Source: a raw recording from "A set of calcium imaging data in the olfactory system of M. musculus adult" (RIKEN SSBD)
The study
Two-photon GCaMP imaging of the living adult mouse olfactory system, from sensory neurons to mitral/tufted (M/T) cells, comparing activity during nasal airflow and during odors at several dilutions.

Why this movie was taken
It is one trial of a concentration series with amyl acetate, ethyl hexanoate and no-odor blanks; nobody chose it for what it shows. The mouse is tracheotomized, with artificial sniffing (one cycle per 0.6 s, inferred). Odor: ethyl hexanoate 1:900 (inferred from the file label). GCaMP3 (brighter when calcium rises) is in M/T cells, probably dendrites in glomeruli (inferred). Both panels show the same 473 x 24 µm strip, 0.66 µm per pixel, enlarged 3x. Top: fluorescence in gray, fixed contrast, lightly smoothed. Bottom: dF/F against the mean of 48-53 s, with 4 µm blur: black no change, red +30%, yellow +80%, white +150% or more, blue -25%, cyan -50%. The 202 frames are 0.109 s apart, each the mean of 3 scans, covering 48.0-69.8 s of a 73 s recording. Stimulus times are not recorded; onset near 55 s is inferred from other sampled trials in the series. No motion or bleaching correction; detector offset not subtracted.

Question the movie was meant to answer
Does fluorescence in this strip change around the presumed odor period, and if so where, when and in which direction?

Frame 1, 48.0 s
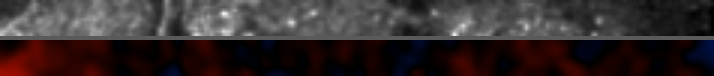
Mitral and tufted cells, the output neurons of the olfactory bulb, probably fill this strip with their dendritic tufts. Inside each glomerulus these tufts receive glutamate from sensory axons that, as known from other work, nearly all carry the same odorant receptor. Periglomerular and short-axon cells, unlabelled here, shape that input through inhibition, so an odor can excite one glomerulus's output cells while suppressing another's. When the tufts depolarize, calcium enters through voltage-gated channels and NMDA receptors and GCaMP3 brightens; lost tonic drive or added inhibition would dim it. Because the tracheotomized mouse is sniffed artificially, airflow reaches the nose on a fixed rhythm and can itself drive sensory neurons mechanically. The trial asks what dilute ethyl hexanoate adds to that background.

The tissue is now in its presumed pre-odor state. Resting fluorescence shows fine-textured neuropil with small bright spots, perhaps dendrite segments, broken by dark gaps that may be vessels or borders between glomeruli. Calcium is near its baseline mean along most of the strip, but tufts at one end sit about 10% above it, reaching 20% at the very edge, possibly from spontaneous or airflow-driven activity. The opposite end is so dim that its small dip may be noise.

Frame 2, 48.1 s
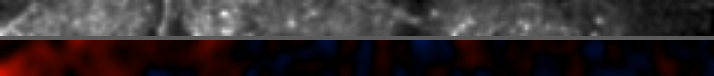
The tufts remain in their presumed pre-odor state, with no clear change over this 0.1 s. The output-cell dendrites at the end that was already raised still sit about 10% above their baseline mean, approaching 30% only at the very edge. Weaker elevation, about 5%, reaches into the neighbouring neuropil, while the rest of the strip scatters faintly above and below zero with no lasting pattern, as expected from noise.

That the raised patch lasts across two independent averages makes photon noise an unlikely cause. In cortical neurons, GCaMP3 takes about 0.2 s to lose half its signal after a short burst [PMC3465963], so a calcium rise from just before the first frame would still be visible now. Spontaneous firing or the last artificial sniff could have produced it, and a sniff-driven rise should recur about every 0.6 s. A small tissue shift at the bright structure on that edge could also contribute, since motion is uncorrected.

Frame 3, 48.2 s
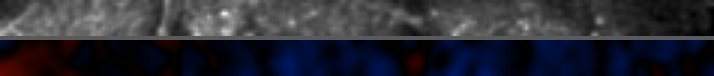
The M/T tufts now read slightly lower along nearly the whole strip, as expected if they are clearing the calcium left by one sniff before the next arrives. Most of it has gone from scatter around zero to a shallow dip, about 3-5% below the baseline mean, and the weak elevation beside the raised end has largely gone. The tufts at that end remain above baseline, though less strongly.

Calcium clearance after a shared sniff-driven rise could lower many glomeruli together, and GCaMP3, with a half decay near 0.2 s in cortical neurons [PMC3465963], is quick enough for a fall of a few percent within 0.1 s. A small shift in focus from heartbeat or breathing remains possible, but the tissue slides by less than about 0.15 µm in the plane. Nothing here singles out one glomerulus as newly inhibited. A dip returning every 0.6 s would tie it to the artificial sniff, through either neural drive or movement.

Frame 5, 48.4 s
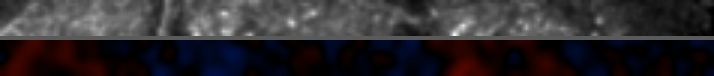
The M/T tufts come back from the dip at different times, which suggests that each group follows its own sniff-driven input. At 48.3 s the tufts just past the first dark gap reach their low, about 7% below baseline, one frame after the group beyond the main dark gap has already turned upward. By 48.4 s the neuropil between them is back at baseline, while tufts at the raised end and the group beyond the main gap read about 2-5% above it.

A shared focus shift would tend to move all these regions at once, so the stagger of about 0.1 s favours neural drive: sensory neurons and output cells are known to lock to the sniff even without odor, with mitral and tufted cells peaking at different phases [PMC7378796]. The bright streak beyond the gap, perhaps a dendrite, leads the recovery and reaches about 10% locally. One cycle cannot establish a rhythm, and changes this small are near the frame-to-frame flicker, so movement still cannot be excluded.

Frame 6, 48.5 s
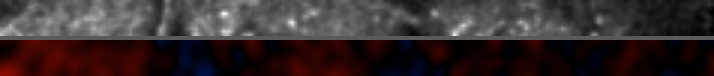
The M/T tufts complete one dip and rebound about 0.5 s after the first frame, close to the sniff period, so most of the strip probably receives a fresh burst of airflow-driven input. The change is clearest at the already raised end, whose elevation, about 7%, now extends almost to the first dark gap, and in the neuropil farther along, which reaches about 4%. Just past the gap, tufts still sit at or slightly below baseline. If the gap is a border between glomeruli, sensory input shared within one glomerulus could produce such a step, since its tufts receive a common drive.

The group beyond the main dark gap holds about 2% above baseline without building further, and its bright streak has already eased. It rose first and is turning first, again as if it leads the others within the sniff. Tissue moving through focus remains an alternative until the cycle repeats at 0.6 s.

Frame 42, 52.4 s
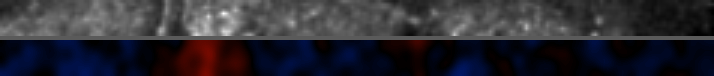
The M/T tufts along the strip have repeated a small calcium rise and fall with nearly every artificial sniff since 48.5 s. Crests of about 2-6% recur every 0.6 s, so airflow alone probably drives this rhythm before any odor. In other mice, airflow from artificial sniffing excites sensory axons in about half of glomeruli [PMC13116878]. The tissue slides by only hundredths of a micrometre in step with the sniff, which makes sideways movement a poor explanation, although focus is not measured.

Tufts just past the first dark gap add a slower, larger activity of their own. They swelled to about 9% near 50.4 s, subsided, and since 52.1 s have climbed again to about 8% on average and 14% locally, while most neighbours sit at or below baseline. The patch is about 45 µm wide, plausible for part of one glomerulus, whose output cells share sensory drive and excite one another. This precedes the presumed odor, so a spontaneous burst or airflow drive is likelier than ethyl hexanoate; in this mouse's no-odor trial the same patch also bursts. The tufts at the end that were raised at 48 s have fallen slightly below baseline, so that elevation was transient.

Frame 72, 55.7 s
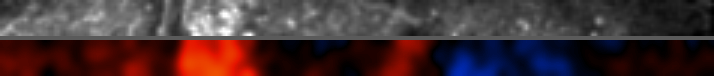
The M/T tufts just past the first dark gap are now taking up calcium strongly, probably as an odor-laden sniff reaches their sensory neurons. The strip kept its sniff rhythm until about 54.6 s. At the next sniff, near 55.1 s, the response changed: these tufts rose to about 14% by 55.3 s, as did a narrow band of neuropil at the main dark gap, while other tufts barely crested. They eased to 5% and then, at 55.6-55.7 s, jumped to 34%, reaching over 40% locally. The rise fills the patch and stops fairly sharply at its edges, as expected if one glomerulus's tufts receive a common burst of glutamate. Tufts across the gap have switched within 0.1 s from about 4% below baseline to 8% above.

Beyond the main dark gap, tufts have done the opposite. They were about 5% above baseline at 54.5 s, missed the next sniff crest, and now sit 6-8% below. Losing both calcium and rhythm just as neighbours are excited suggests suppression, probably through interglomerular inhibition or lost airflow drive; bleaching cannot act this locally and abruptly, though focus drift is not excluded. Because the patch past the gap was already active earlier, its jump alone would not prove odor drive.

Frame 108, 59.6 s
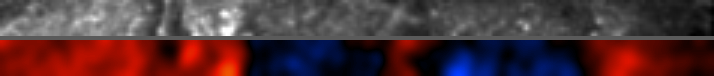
The M/T tufts on both sides of the first dark gap hold raised calcium and pulse with every sniff, a strong candidate for an ethyl hexanoate response. Those before the gap jumped to about 21% at 55.8 s and have crested every 0.6 s since, growing to about 30-34% with troughs well above baseline at first near 7%, as if sensory input arrives with each sniff before calcium is cleared. Their swing is about twice its pre-odor size. Tufts past the gap keep cresting near 40%, most recently 37% at 59.4 s, although the middle of their patch has weakened slightly. At the dim far end, tufts have risen more slowly to about 20%, cresting 0.1-0.2 s later than the others.

The group beyond the main gap remains about 6% below baseline, deeper at its bright streak, and its sniff rhythm has almost vanished. Neuropil next to the active patch first rose slightly, then slipped to about 4% below with its rhythm also reduced. Because the sniff clearly continues elsewhere, a movement artifact should not disappear selectively here. Inhibition from periglomerular, short-axon or granule cells probably silences the airflow response; weaker sensory drive could do the same. In awake mice, excited and suppressed M/T glomeruli likewise lie in one field [PMC11908152].

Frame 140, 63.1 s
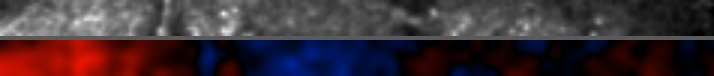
The M/T groups leave their odor-period states in two steps, which probably separates glomeruli with different inputs or inhibition. Near 61.0 s the suppressed group beyond the main gap recovers: its calcium returns to baseline within about 0.2 s, wavers, and from 61.6 s crests with the sniff again. Almost together, tufts just past the first gap stop pulsing and fall from 29% to baseline by 61.5 s, and the band at the main gap fades. The shared timing suggests that the odor ended then, with release from inhibition in one group and lost excitation in the other.

The tufts before the first gap outlast them. Their crests grow to about 40% at 61.9 s, exceeding 45% locally at 62.4 s, then halve to 18% by 62.8 s and continue at about 20%. Lingering odorant in the mucus, slow receptor deactivation or lifted inhibition could prolong their drive. The far-end tufts decline gradually between 60.8 and 62.8 s. Neuropil beside the patch past the gap stays about 8% below baseline with little rhythm, so its suppression, if real, outlasts the others. The return of both calcium and sniff rhythm beyond the main gap argues against bleaching and makes tissue movement an unlikely cause of that dip.

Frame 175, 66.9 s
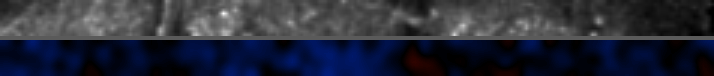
The M/T tufts before the first dark gap gradually end their calcium rise, while the formerly suppressed group beyond the main gap rebounds above baseline. The first group steps down from about 18% at 63.1 s through sniff crests of 14%, 8-10% and 4-6% to near zero by 66.2 s. Such fading pulses suggest that each sniff brings less drive, as odorant clears or receptors adapt, because GCaMP3 alone would decay much sooner.

The rebounding group crests at about 9% at 63.5 s, 14% at its bright streak, and stays near 5-7% at each crest until about 65.9 s before settling. Its sniff rhythm is somewhat larger than before the presumed odor, as release from inhibition or rebound firing could produce; slow drift may contribute to the offset but would not restore a rhythm. Neuropil next to the patch past the gap remains about 7% below baseline and pulses weakly until it begins to recover near 66.6 s. No such lasting dip appears there in this mouse's no-odor trial, so prolonged suppression is plausible, with drift still possible. The shared rise around 66.7 s and dip by 66.9 s are one ordinary, weak sniff cycle.

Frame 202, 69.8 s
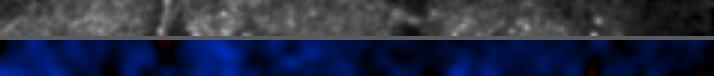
The M/T tufts on both sides of the first dark gap end the recording quiet, with no return of their earlier calcium rises. Only weak sniff cycles remain. Tufts just past the gap stay about 8-12% below baseline, slightly lower than most neighbours. Inhibition after excitation could do this, but bleaching or drift could too, and the baseline mean includes this patch's own activity near 50 and 52 s, so it may simply be at rest.

The group beyond the main gap rises to about 2% above baseline at 69.4-69.5 s, 10% at most at its brightest points, then falls to 7% below by 69.8 s. This is one more turn of the 0.6 s rhythm it has kept since about 61.6 s, so airflow-driven calcium is likelier than an isolated movement.

Overall, the best candidates for an ethyl hexanoate response are the rises flanking the first gap, the slower rise at the far end, and the suppression with lost sniff rhythm beyond the main gap. Compared with this mouse's no-odor trial, the sustained rise before the gap and this suppression have no counterpart. Tufts past the gap also burst without odor, though less strongly, so their share is less certain. One trial at this dilution, without stimulus times, still cannot fully prove odor drive.

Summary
Mitral and tufted cells gather sensory input in glomerular tufts, where depolarization admits calcium and GCaMP3 brightens. Before 55 s, most tufts rose and fell by a few percent every 0.6 s, probably because each artificial sniff drives sensory neurons mechanically. Those just past the first dark gap also swelled slowly to about 9% near 50.4 and 52.4 s.

From about 55.0 s the groups diverged. Tufts past the gap rose to 14%, then at 55.7 s tufts on both sides rose together. Before the gap, calcium crested every 0.6 s at about 23% growing to 40%; past it, at about 40%. Far-end tufts rose more slowly to 20%. Tufts beyond the main gap fell about 6% and almost lost their sniff rhythm. Near 61.0 s these last tufts recovered and those past the first gap fell to baseline by 61.5 s. Tufts before the gap lasted until 62.5 s, halved by 62.8 s and faded by about 66 s. Meanwhile the released group overshot by up to 9%. The strip ended slightly low, perhaps through drift or bleaching.

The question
Yes. Fluorescence increases from about 55.0-55.7 s in tufts flanking the first dark gap, in a band at the main gap and at the far end. It decreases from about 55.0 to 61.0 s beyond the main gap, and later and more weakly in the neuropil between. Percentages probably understate the true change because the detector offset remains.

The decrease is small but has sharp timing, and the sniff rhythm disappears there while it strengthens elsewhere. That favors suppression over bleaching or movement; in-plane shifts are below about 0.2 µm, though focus is not measured. This mouse's no-odor trial lacks the sustained rise before the gap and the suppression. It does show bursts past the gap, averaging about 8% against 29% here. The movie therefore answers where, when and in which direction, and the blank makes ethyl hexanoate the likely cause. One trial without stimulus times leaves it unproven.

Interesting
1. The odor period redistributes sniff-locked activity: the rhythm doubles before the first gap, from about 5% to 10% amplitude, while beyond the main gap it drops from about 2.6% to 0.7% and then returns with an overshoot. Inhibition may cancel the airflow response, as excited and suppressed M/T glomeruli coexist in awake mice [PMC11908152]. I am confident of the change, moderately of inhibition. Sensory-axon imaging and local GABA-receptor block, with a calcium-insensitive fluorophore, would test this.

2. Tufts across the first gap differ: those past it start earlier, stop near 61 s and burst without odor; those before it outlast them by about 1.5 s. Before the gap, amyl acetate in this mouse evokes only a brief rise of about 2 s, so the sustained response may depend on the odor. They are probably separate glomeruli with different receptors or inhibition. I am fairly confident of the difference, not of its cause; repeated randomized odors and blanks would help.

3. Before the gap, tufts farther away build to about 45% by 61.9 s, while those beside it plateau near 30% from 56.5 s. At 63.1 s they remain about 20% and 10% raised. Two glomeruli may adjoin, or one may be unevenly driven. My confidence is low; sparse labeling and wider imaging would help.

